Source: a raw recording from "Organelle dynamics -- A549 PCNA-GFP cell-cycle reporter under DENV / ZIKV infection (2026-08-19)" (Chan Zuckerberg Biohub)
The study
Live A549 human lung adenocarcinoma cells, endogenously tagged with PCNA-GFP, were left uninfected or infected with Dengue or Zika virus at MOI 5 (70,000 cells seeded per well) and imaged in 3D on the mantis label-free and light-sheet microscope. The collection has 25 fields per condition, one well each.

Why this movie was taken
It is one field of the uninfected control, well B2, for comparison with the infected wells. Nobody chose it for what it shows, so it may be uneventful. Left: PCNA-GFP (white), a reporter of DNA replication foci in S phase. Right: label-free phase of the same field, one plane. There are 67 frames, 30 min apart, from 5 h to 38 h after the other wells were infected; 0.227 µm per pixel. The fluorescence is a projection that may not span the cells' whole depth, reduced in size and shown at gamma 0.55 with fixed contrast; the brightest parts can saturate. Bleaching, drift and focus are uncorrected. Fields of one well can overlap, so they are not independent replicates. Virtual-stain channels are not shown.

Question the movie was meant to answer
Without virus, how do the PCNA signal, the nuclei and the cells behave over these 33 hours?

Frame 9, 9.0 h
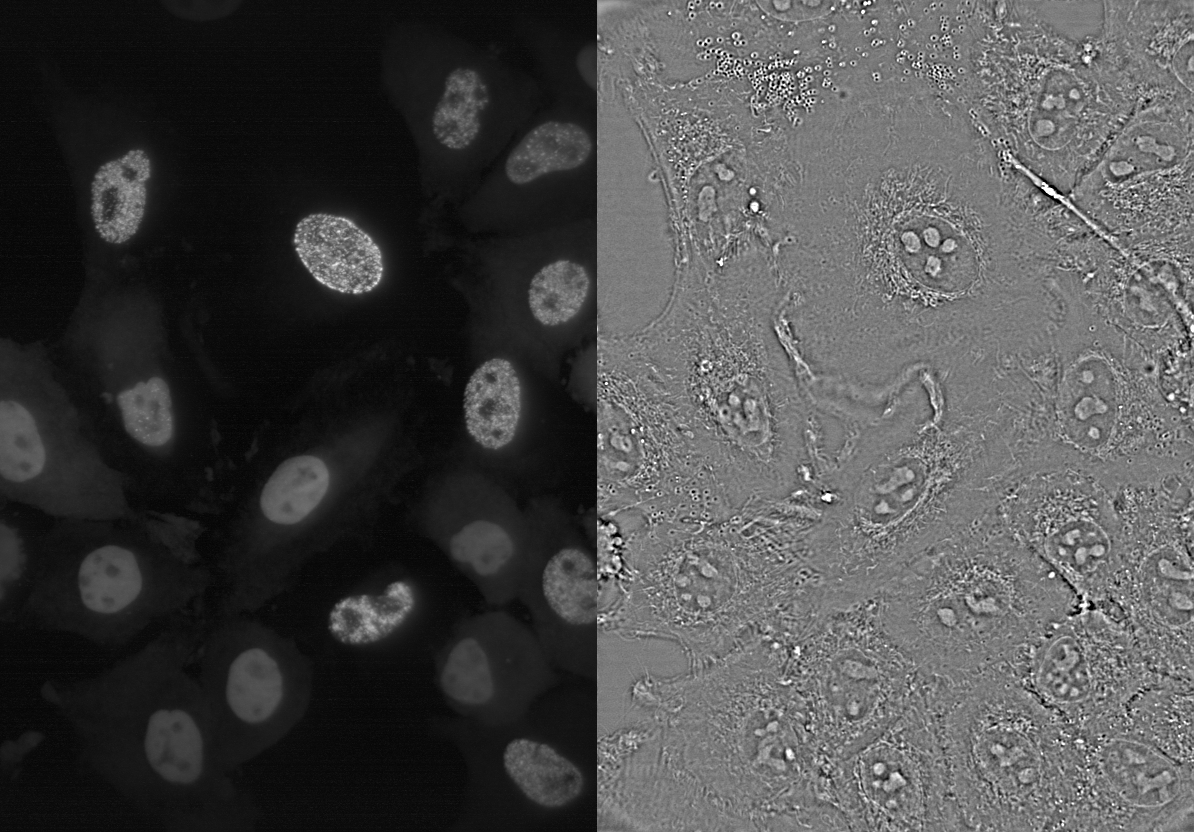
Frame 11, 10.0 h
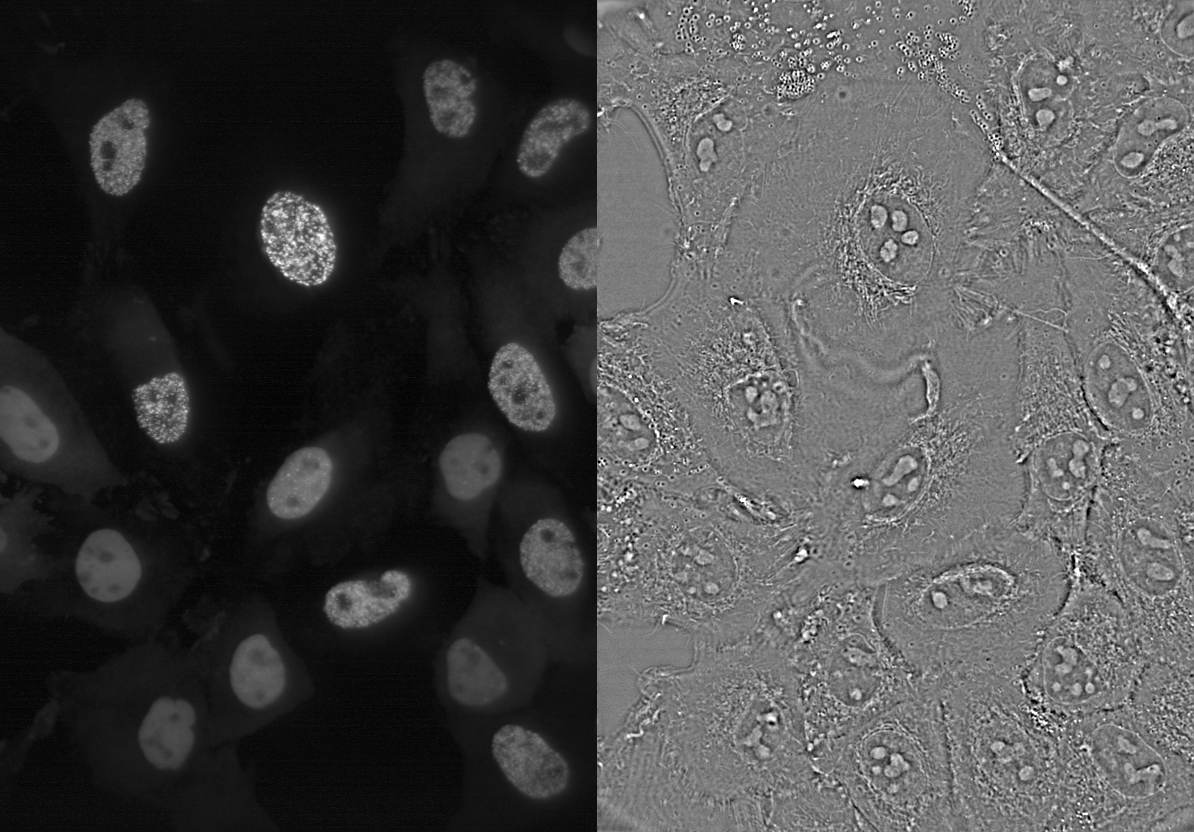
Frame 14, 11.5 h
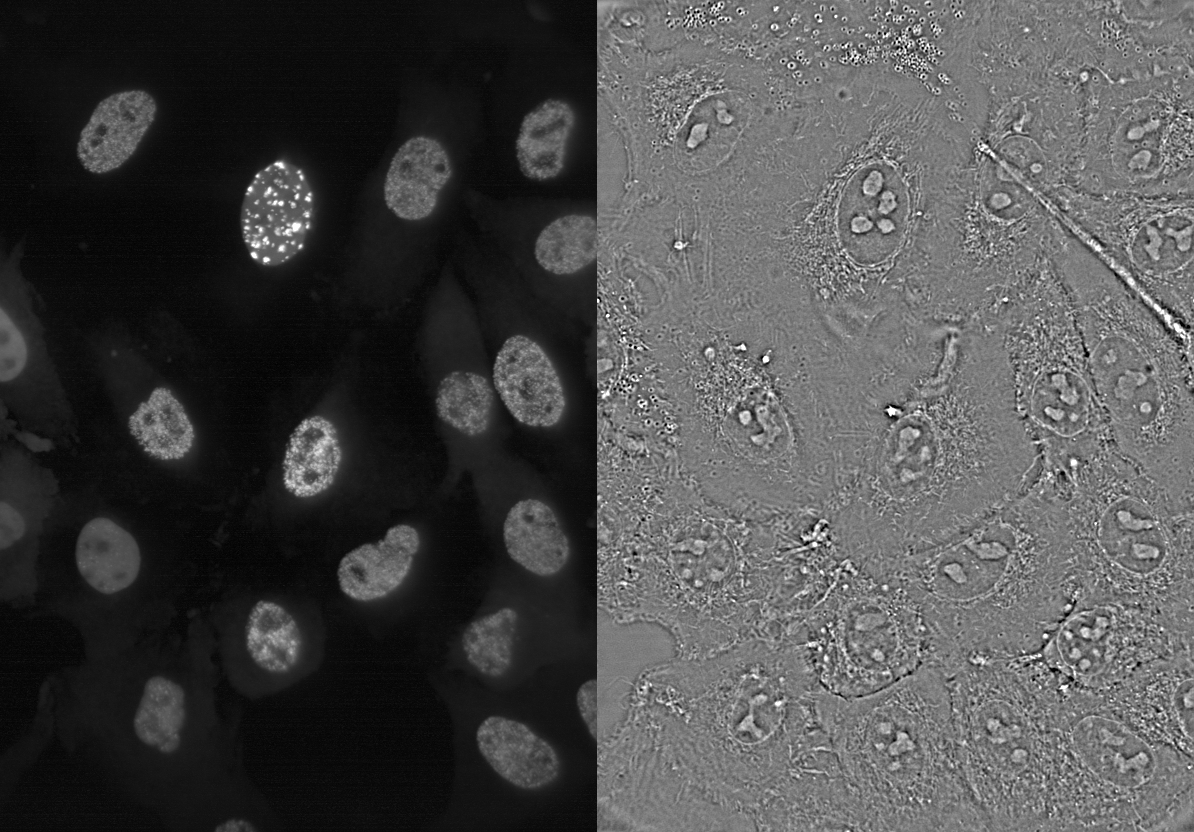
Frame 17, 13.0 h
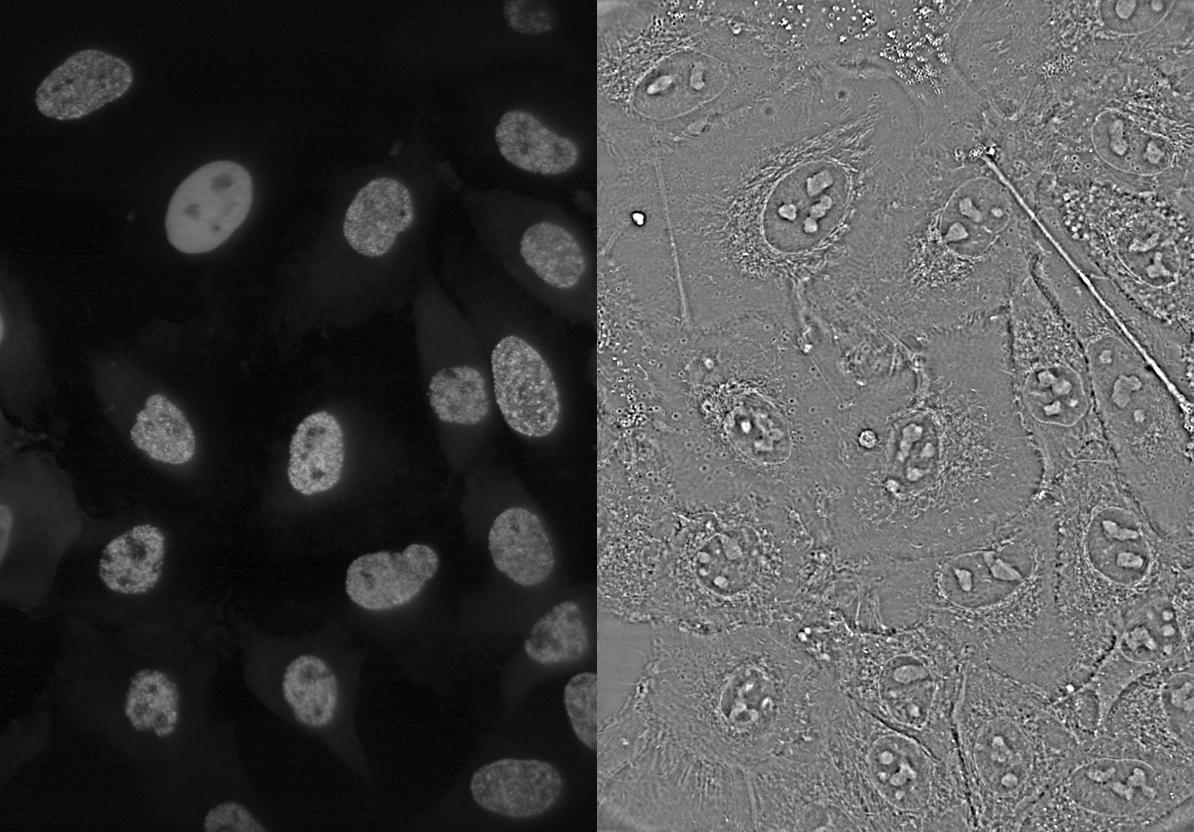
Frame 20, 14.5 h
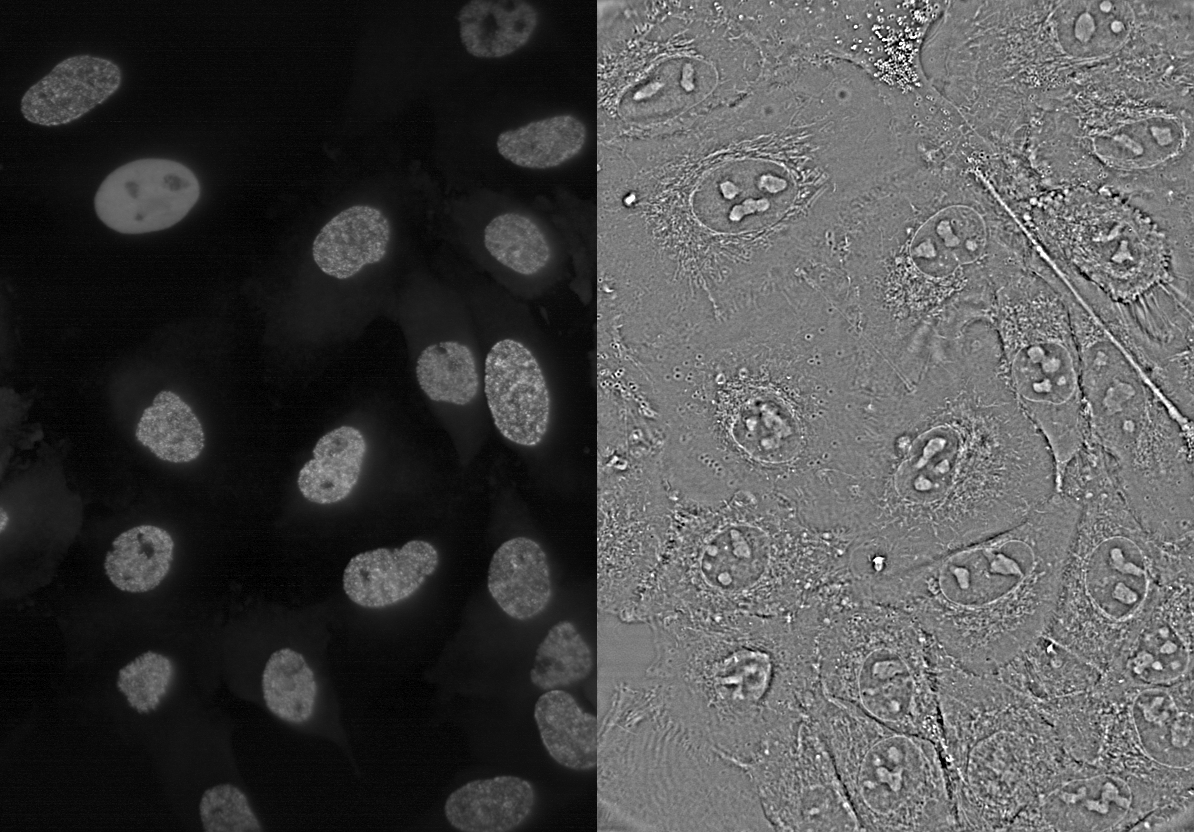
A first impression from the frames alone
Replication foci fade almost completely twice and return within one roughly 20 h S phase, followed by non-division. Seen: the nucleus fills with coarse PCNA foci by 8.5 h and becomes nearly smooth near 18.5 h. Foci return by 19-20 h, fade again at 23.5-24.0 h, and are coarse again by 25.5 h. Bulk foci are lost only at about 28 h, and the cell has not divided by 38 h. Neighbouring nuclei keep their contrast in the same frames, so a field-wide focus change does not explain it. Established: PCNA foci mark loaded clamps, and checkpoint signalling can suppress new origin firing. Inference: firing may pause nucleus-wide between replication-timing blocks and then resume, as in an intermittent intra-S checkpoint. The alternative is an orderly early-to-mid and mid-to-late transition made unusually visible, or this thick nucleus drifting out of the projected depth.

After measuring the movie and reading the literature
A cell seems to pause DNA copying, then restart
In one uninfected lung cancer cell, the bright spots that mark DNA copying almost vanished from the nucleus for about two hours and then returned for a last round of coarse spots, a gap not seen in the other nuclei measured, although copying itself was not measured.

The tests that would settle this, EdU, a checkpoint or CDK2 reporter, DNA content and the z-stack, cannot be run on this projection. What follows is about PCNA foci in one cell, not proven DNA synthesis.

PCNA sits in foci where DNA is being copied and spreads through the nucleoplasm when copying stops (established). Nuclei in this well generally follow one course: foci appear abruptly, contrast dips, then climbs to coarse late foci and collapses.

The lobed nucleus, tracked through all 67 frames, departs from it. Contrast dips at 18.5 h (0.152), recovers, and falls to 0.131 at 24 h, near the non-S baseline of 0.09-0.11. It rebounds to 0.447 at 26.5 h, and S ends at about 28 h. The second fade is near-complete and lasts 1.5-2 h; the first leaves visible speckle, so the reader's 'almost completely twice' is half right. In six movies, 85 nuclei show S foci and 58 are seen to end S; this is the only verified mid-to-late gap, 1 of 58. The fields share a well and may overlap.

For the second fade, loss and reloading of PCNA is the best reading. Mean signal falls to 0.80 while nucleoplasm rises to 1.07, and both reverse on refilling (1.28, 0.82). Blurring gives a different signature, with mean almost kept (231 against 187). Neighbours gain contrast in the same frames, and all parts of the nucleus act together.

Several measurements go against it or weaken it. The redistribution is smaller than at typical S ends (mean 0.70, nucleoplasm 1.31), edge sharpness fell to 0.83 and total projected signal to 0.79. The nucleus changed shape shortly before. A projection that misses part of the depth could still hide some foci, so I keep 0.08 for that. For the first fade, recovery raised nucleoplasm and total signal together, which redistribution does not predict; it may be focus or an ordinary fluctuation.

A pause between mid and late replication is an inference; a checkpoint as its cause is untested. Non-division by 38 h adds nothing, since two undisturbed neighbours stay undivided longer after S. Nor is a 19 h S phase unique.

The record has no paper. The nearest work opened, PMC6436092, already shows spontaneous ATR-linked slowing of replication in unperturbed cells, and PMC11765805 shows drug-induced reversible PCNA removal. What remains new is the depth and position of one event. EdU pulses and the archive's z-stacks and other control fields should come next.

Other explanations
(a) Focus loss or nucleus leaving the projected depth: 0.08 for fade 2, 0.3 for fade 1. Simulated blur of fade 2 fails on mean and p10, and neighbours stay contrasted; but a blur test does not exclude foci lying in planes outside the projection. The nucleus changed shape and tilt at about 21.5-22 h, before the fade, and total signal fell; for fade 1, total and p10 both moved with recovery. 
(b) Extreme of the ordinary mid-to-late transition: 0.2. Other nuclei pass fine to coarse with rising contrast (tracks 4, 7, 9, 12), so the gap is not usual, but one case may be the tail. Fade 1's depth ratio (1.97) lies within the 1.1-2.25 range of ordinary post-onset dips. 
(c) S ended at 23 h and re-replication followed: 0.05. No coarse late pattern before and no early pattern after; DNA content not measured. 
(d) dNTP, histone or PCNA-loader shortage, or stress of a lobed nucleus, without checkpoint: 0.25, untested. 
(e) Track swap, repeated frames, saturation: not supported.

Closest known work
Nearest: PMC6436092 (opened). Same: unperturbed S phase, spontaneous ATR-linked CDK2 dips with lower global DNA synthesis. Differs: MCF10A, CDK2 sensor and nucleotide pulses, frequent and graded; near-complete loss of PCNA foci and a fixed place in S not seen in the passages read. Left as new: only a single deep, reversible loss of foci before the late pattern. 
PMC11765805 (opened, passages): live PCNA removal and return in the same cell, but imposed by hydroxyurea, in HeLa/PC3/DU145, within minutes. 
PMC7619400 (opened, passages): RFC/PCNA depletion and checkpoint feedback proposed for unperturbed S; no single-cell live pause in passages read. 
PMC5464964 (opened, passages): endogenous mRuby-PCNA granularity rises to a maximum at the end of S; no reversible fade in passages read. 
PMC3447815 (opened, passages): live endogenous PCNA patterns in S; no gap in passages read. 
PMC6410103 (opened, passages): review; little known of the intra-S checkpoint in unperturbed S. 
The '3C pause' is recalled from memory, not found in the search: a lead only.

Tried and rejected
Field-wide focus change (neighbours); simple blur for fade 2; track or segmentation error; saturation; repeated frames. Second cases other3-59, Zika-34, Zika-20, main-63 and slow nuclei other3-0, other3-4, main-26 viewed and not accepted. Edge sharpness dropped as evidence: it fell at the dip, and also falls at ordinary S ends. Return of foci to the same sites: inconclusive. Field-overlap test: not interpretable. Non-division: rejected as evidence.

